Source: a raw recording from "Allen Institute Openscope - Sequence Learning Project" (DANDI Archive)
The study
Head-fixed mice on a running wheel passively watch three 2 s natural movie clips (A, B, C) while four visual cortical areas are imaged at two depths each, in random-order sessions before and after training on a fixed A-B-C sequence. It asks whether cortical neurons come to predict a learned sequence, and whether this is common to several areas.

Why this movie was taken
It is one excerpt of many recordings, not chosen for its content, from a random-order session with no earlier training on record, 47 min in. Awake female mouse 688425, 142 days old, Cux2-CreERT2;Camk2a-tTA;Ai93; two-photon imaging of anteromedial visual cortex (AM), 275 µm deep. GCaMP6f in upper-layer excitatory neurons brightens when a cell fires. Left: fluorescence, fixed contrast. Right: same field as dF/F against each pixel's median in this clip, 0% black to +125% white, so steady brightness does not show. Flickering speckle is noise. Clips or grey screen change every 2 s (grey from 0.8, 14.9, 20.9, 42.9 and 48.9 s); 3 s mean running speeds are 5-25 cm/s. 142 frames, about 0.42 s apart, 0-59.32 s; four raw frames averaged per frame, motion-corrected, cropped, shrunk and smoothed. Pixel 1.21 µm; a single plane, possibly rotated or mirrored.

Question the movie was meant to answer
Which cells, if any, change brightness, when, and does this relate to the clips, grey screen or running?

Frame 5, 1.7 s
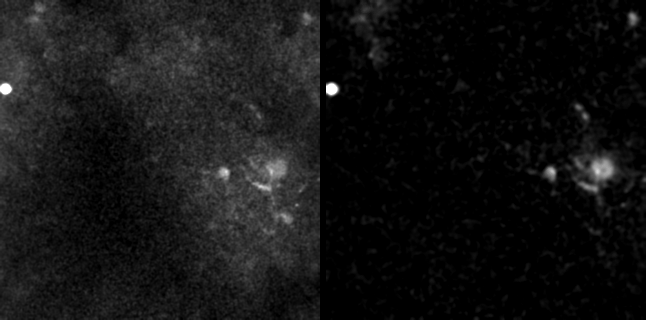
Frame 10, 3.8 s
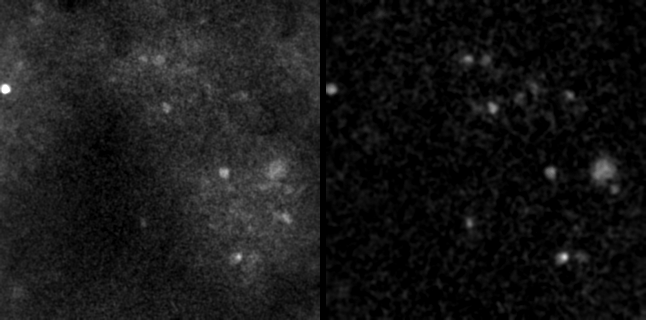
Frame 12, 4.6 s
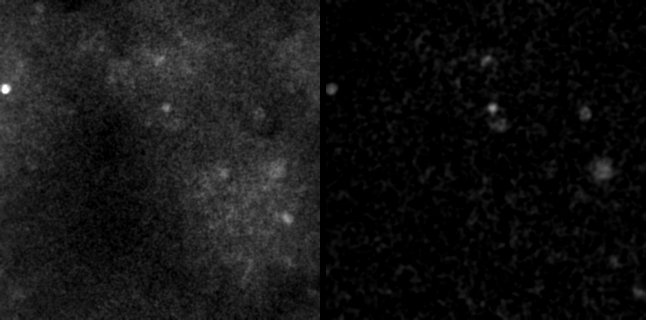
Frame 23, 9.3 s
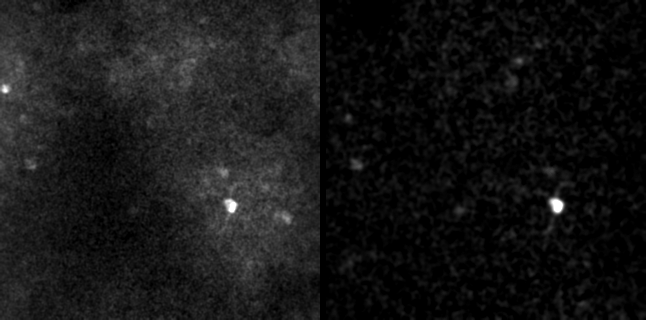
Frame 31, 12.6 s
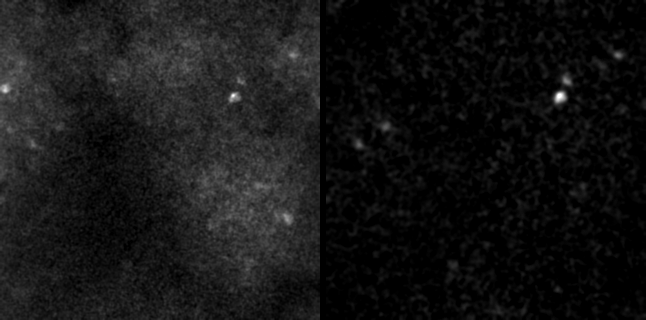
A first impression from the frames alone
A neuron that may need grey screen and running together. Seen: this soma is up in the first four greys (for example 1.7, 16.8, 21.9-23.1 and 43.8-44.6 s) but silent throughout the fifth (48.9-50.9 s). Background and earlier analysis: 3 s mean speed was about 14-25 cm/s around the first four and about 6 cm/s around the fifth; a matched recording a week later reportedly split the same way. Inference: with no visual flow on screen, running creates a mismatch between expected and actual flow, so the cell could report locomotion in the absence of flow rather than clip offset. It also fires at 18.5 and 57.2 s during clips, so the rule is not exclusive. Noticed after the fact, with one failure here.

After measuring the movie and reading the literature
Neuron answers grey screen only during faster running
One neuron in a mouse's higher visual cortex fired in 8 of 8 plain grey screens shown while the mouse ran fast and in 0 of 3 shown while it moved slowly, over two one-minute clips a week apart; the slow cases come from only two slow spells, and the cause was not tested.

Not tested: why the cell does this. Mismatch would need vision coupled to running, and running against arousal would need pupil and full-rate wheel speed; neither is in these clips.

What is seen concerns one cell. A small soma in AM brightens during each of the first four greys, to dF/F of about 1.25-1.6, and stays flat through the fifth. The split survives changes of ROI size and neuropil correction, and the silent cell is still in focus while others fire. Mean speed was 18-25 cm/s in the effective greys and 6 in the other.

The same soma is found a week later (template match 0.83 with the same landmarks). It was active in 4 of 4 greys at 17-21 cm/s and 0 of 2 at 8-9 cm/s. Together this is 8 of 8 against 0 of 3 (Fisher p=0.006), but the three failures fall in two slow bouts. Sliding the speed record against fixed greys, which respects bouts, gives p=0.10 and 0.05 per session and 0.0075 jointly. B-to-grey transitions, and 4 s and 6 s intervals, include both active and silent greys.

Across sessions, held-out r is about 0.6 for grey alone, 0.36 for speed alone, 0.69 for their sum, and 0.74-0.80 for grey gated at a threshold chosen afterwards. The product is no better than the sum in one direction, so a true interaction is favoured only modestly. Only 6 of 41 fast clips were clearly active, so silence in 6 slow clips says little.

Mismatch is allowed but not shown. Low-flow preference plus running gain gives the same pattern in open loop (PMC8655498; PMC10632662). Among fast greys the response did not grow with speed, on four points per session. Five of eight responses began 0.5-1.1 s into grey, but one began at onset and two had firing before it, so timing does not decide. My preferred reading is a blank or low-contrast preference gated by running or arousal.

Averaging and excerpting blur onset times and leave few slow greys; they do not plausibly create selective silence. Other cells also respond in greys, in slow as well as fast ones, and one cell seems to split the opposite way, so the claim is not about the field.

The nearest opened paper is PMC8655498, in V1 with stopped gratings. Stable single-cell locomotion modulation (PMC5289925) and running-enhanced low-contrast responses (PMC7591255) are also known in V1. What remains new is one AM cell with this split, repeated after a week; no paper for the dataset was found.

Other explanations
1. Visuomotor mismatch (running without flow), about 15%. For: the same conjunction. Against, weakly: no growth with speed among fast greys (n=4 per session, 3 s bins) and firing in some clips. Not testable: open-loop running against slow cannot separate mismatch from feature preference plus gain (PMC10632662).
2. General arousal, pupil or eye position instead of running, about 15%. Not separable here; pupil and running gave nearly identical tuning in PMC8967903.
3. Chance or unrelated failures, about 10%. Trial Fisher p=0.006, second session alone 0.067, bout-respecting joint shift 0.0075. The cell was picked after the fact in the first clip; only the second clip is a repeat, and it holds one slow bout. 
4. Preceding clip or adaptation: disfavoured. Greys after B are active three times when fast and silent twice when slow. A 4 s interval between grey onsets gives one active (42.8 s) and one silent grey (14.8 s) in rec_16015352; 6 s gives one of each in the main movie.
5. Focus loss, neuropil leakage or field-wide silence: disfavoured by checks.
6. Clip offset alone or running alone: not sufficient. 3 of 11 greys (all slow) were silent, and 35 of 41 fast clips stayed below 0.15.

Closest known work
Nearest: PMC8655498 (opened at passages). V1 units respond when open-loop gratings stop, more strongly when the mouse runs, explained by feature preference plus locomotion. Same: loss of flow x running, open loop. Differs: V1, stopped grating not grey, electrophysiology, population.
PMC10632662 (opened at passages): mismatch should be defined as closed-loop running against open-loop running, a test these clips cannot supply.
PMC7591255 (opened at passages): Cux2 layer 2/3 cells in V1 respond more at low contrast and running enhances this. Its layer 2/3 model highlights low contrast and running, not the blank, so grey is an extension.
PMC5289925 (opened at passages): each V1 neuron's locomotion modulation is stable over 14 days.
PMC8967903 (opened): mixed running tuning in VISam, net negative during stimuli, more varied without.
PMC5030095 (opened at passages): V1 excitatory cells are modulated by running on a grey screen.
PMC12796763 (opened at passages): running enhances speed encoding in medial areas.
Left as new: one AM excitatory cell with this grey-and-running split, repeated a week later.

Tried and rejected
Focus, neuropil weight and ROI size checks; preceding-clip and interval checks; grey-only and speed-only models; time shifts and speed-record shifts.
Measurements against or complicating the reading: field-wide activity is higher in fast greys than fast clips in the second session (0.054 against 0.027; main 0.042 against 0.035), and it is as high in slow greys (0.064; main 0.033) and slow clips (0.053; main 0.055). So greys engage other cells too, though not with this split. In the second session a second ROI (x=18, y=274) is above 0.1 in all fast greys and at 0.05-0.06 in slow ones, a marginal gap of 0.04. Opposite splits exist: ROI x=294, y=48 in the main movie (gap 0.57) and x=293, y=42 in the second (0.10), probably one cell by the registration; with one slow bout per clip, such gaps can arise from any burst then. 
Raw data handling: averaging four frames blurs onsets by about 0.4 s and can place firing slightly early; smoothing and 3 s speed means hide brief speed changes; one-minute excerpts give few slow greys. None would silence one soma in three greys and leave neighbours active. Display saturation clips some bright pixels, which can lower peaks but not create the silence.

